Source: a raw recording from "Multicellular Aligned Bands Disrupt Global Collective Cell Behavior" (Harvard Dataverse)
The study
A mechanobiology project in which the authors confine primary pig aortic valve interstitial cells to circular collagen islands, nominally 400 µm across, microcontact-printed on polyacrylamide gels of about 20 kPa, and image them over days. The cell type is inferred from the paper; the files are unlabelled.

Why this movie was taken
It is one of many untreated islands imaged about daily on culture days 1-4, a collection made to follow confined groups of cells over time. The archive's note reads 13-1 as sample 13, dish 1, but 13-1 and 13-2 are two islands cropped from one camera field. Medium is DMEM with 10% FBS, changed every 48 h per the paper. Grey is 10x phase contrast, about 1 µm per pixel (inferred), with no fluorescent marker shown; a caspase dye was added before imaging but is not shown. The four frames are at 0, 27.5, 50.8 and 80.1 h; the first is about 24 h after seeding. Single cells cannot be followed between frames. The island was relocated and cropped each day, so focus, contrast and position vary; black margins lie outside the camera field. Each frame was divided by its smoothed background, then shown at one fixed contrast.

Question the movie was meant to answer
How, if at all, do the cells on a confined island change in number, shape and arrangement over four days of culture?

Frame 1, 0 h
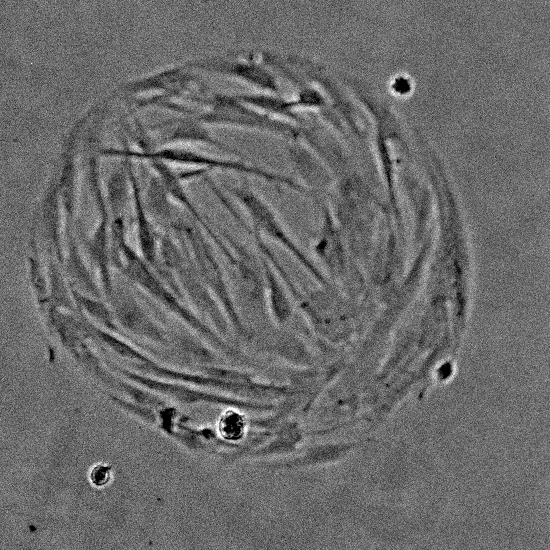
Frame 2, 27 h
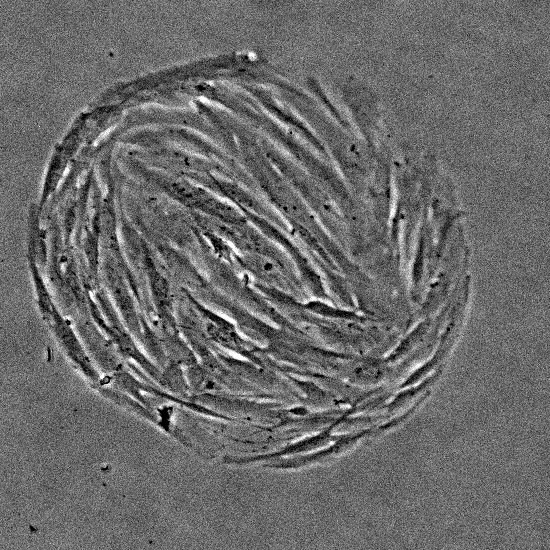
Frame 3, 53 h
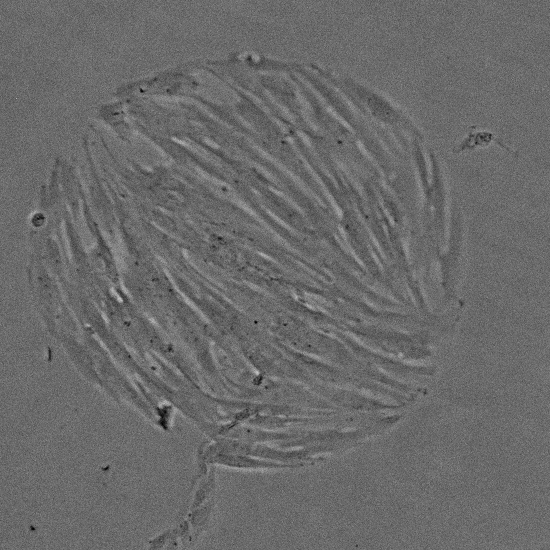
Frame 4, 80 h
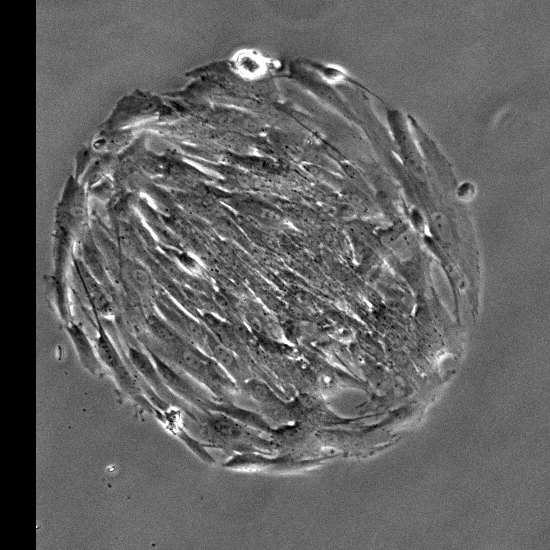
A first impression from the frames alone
The two convergence zones may have different fates: crowding and overlap at one, openings at the other. At 27 h two zones of converging orientation sit near opposite ends of the band. At 80 h the upper-left end holds short, bright, differently oriented cells that seem to overlap, while the smooth, outlined patches gather toward the lower-right end. In other cell layers, orientation defects can gather or lose cells depending on defect type. Two defects of the same sign should behave alike, so the asymmetry suggests uneven local tension, different defect types or simple chance. The defect link is a guess.

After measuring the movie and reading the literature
Same-type pattern faults; different fates not shown
On one round patch of pig heart-valve cells, the two places where the cell pattern converges are the same type of pattern fault, and the later crowding at one and openings at the other is a small difference that our tests, which could only catch large gaps, did not separate from chance.

The difference between the two ends did not pass its main test. When the pair of ends is rotated around the island at 80 h, differences as large as the observed one are common: p=0.11-0.14 for bright edges, 0.58-0.94 for smooth area, 0.22-0.44 for disorder. A planted-gap control shows that this test catches only large gaps, about 25-35 pixels in radius. It therefore fails to support the claim and cannot exclude a small effect. Tension, overlap and cell loss could not be tested.

What holds is the pattern. Spindle cells lining a round rim must contain orientation faults with total charge +1. In this island two interior +1/2 defects lie at about 0.75 and 0.68 of the radius at 27 h, and at about 0.79 and 0.84 at 80 h, over several smoothing scales. At 51 h neither is stable inside the island, so their continuity is inferred. The ends are thus the same type at both visits where both are resolved, which removes the first reader's defect-type explanation. Two interior +1/2 defects occur on at least one visit in 3 of 3 other islands, as reviewed for discs of spindle cells.

Some measurements favour the first reader. The upper-left end has the most bright edges of 12 outer sectors (0.172 against 0.08 at the lower-right), though the ends were equal at 27 h; texture also shifted toward it. Smooth area is scarce there, at the 0-17th percentile of rotations. Others go against: the upper-left is less disordered than the lower-right, smooth area at the lower-right is ordinary (36th-72nd percentile), only 1 of 4 lower-right patches matches bare gel, and the upper-left has a pale patch too. The list of patches close to 27 h defects (p=0.022) was not blind, and gave p=0.156 with 80 h defects.

Processing could contribute. Each frame was divided by its background and contrast differs threefold between the last two visits. At 80 h the rim is brightest toward the bottom in 3 of 4 islands, so shared lighting may tilt brightness. One phase plane cannot show overlap.

In 0 of 3 other islands did one end crowd while the other opened. Bare rim wedges appear near earlier defects in 2 of 3, no closer than chance (p=0.32-0.91).

My reading, at about 65%, is a known pair of like defects with local variation. The nearest opened paper is PMC8767198; only the unproven unequal fate would be new. The source paper could not be opened.

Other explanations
Different defect types at the two ends (about 3%): against, both +1/2 at frames 2 and 4; at finer scales extra paired defects appear near the ends at frame 4, so a local pair is not excluded.
Uneven local tension (about 15%): for, one gel-like opening at lower-right, the upper-left bright edges, and rim wedges in 27-2 and 7-1; against, no association above chance; traction was not available, so the cause is untested.
Optics (about 15%): frame 4 has far higher contrast than frame 3 (SD 38 and 12), and the rim is brightest toward 71-97 degrees in 3 of 4 islands at frame 4, including this one (73 degrees, the largest change), so a shared illumination direction may contribute. My earlier statement that no common direction exists was too strong. Against, gel-like texture in one patch is not made by shading.
Intact flat cells: possible for 3 of 4 lower-right patches.

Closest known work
Nearest: PMC8767198 (opened), which reviews Duclos et al. 2017: spindle-shaped cells in a disc have just two +1/2 defects, predicted at 0.669R. Same: two +1/2 at 0.65-0.75R at 27 h. Differs: here 0.79-0.84R at 80 h; the passages read do not cover late crowding or gaps. Left as new: only the unproven unequal fate.
PMC10372565 (opened): reviews cell gathering at positive and dispersal at negative defects, not universal; studies fibroblasts at imposed integer defects. Differs: no pair of like half defects with unequal fates in the passages read.
PMC13469578 (opened): model in which pairs of +1/2 defects start holes at low friction, with prior MDCK work on soft substrates. Differs: mobile epithelium.
PMC8478414 (opened): fibroblasts in discs; cites compressive stress and exclusion at defects. Differs: radial edge alignment.
PMC10112887 (not opened, seen): model linking extrusion to defects.
PMC10778193 (opened): same group, valve-cell spheroids; not this question.

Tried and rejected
Different defect types: against at 2 of 2 visits with both ends resolved. Smooth-patch mask: finds the visible bare wedges in 27-2 and 7-1 but also flat flank cells and gel beyond the edge, so not a clean gap detector. Gap-to-defect rotation test: only the non-blind list in the main island passes. End-difference test: no p below 0.05 in 4 islands; planted control detects only large gaps. Absolute brightness over time: not used, contrast changes between visits. Not runnable: traction, nuclear overlap, blind scoring by a second observer.

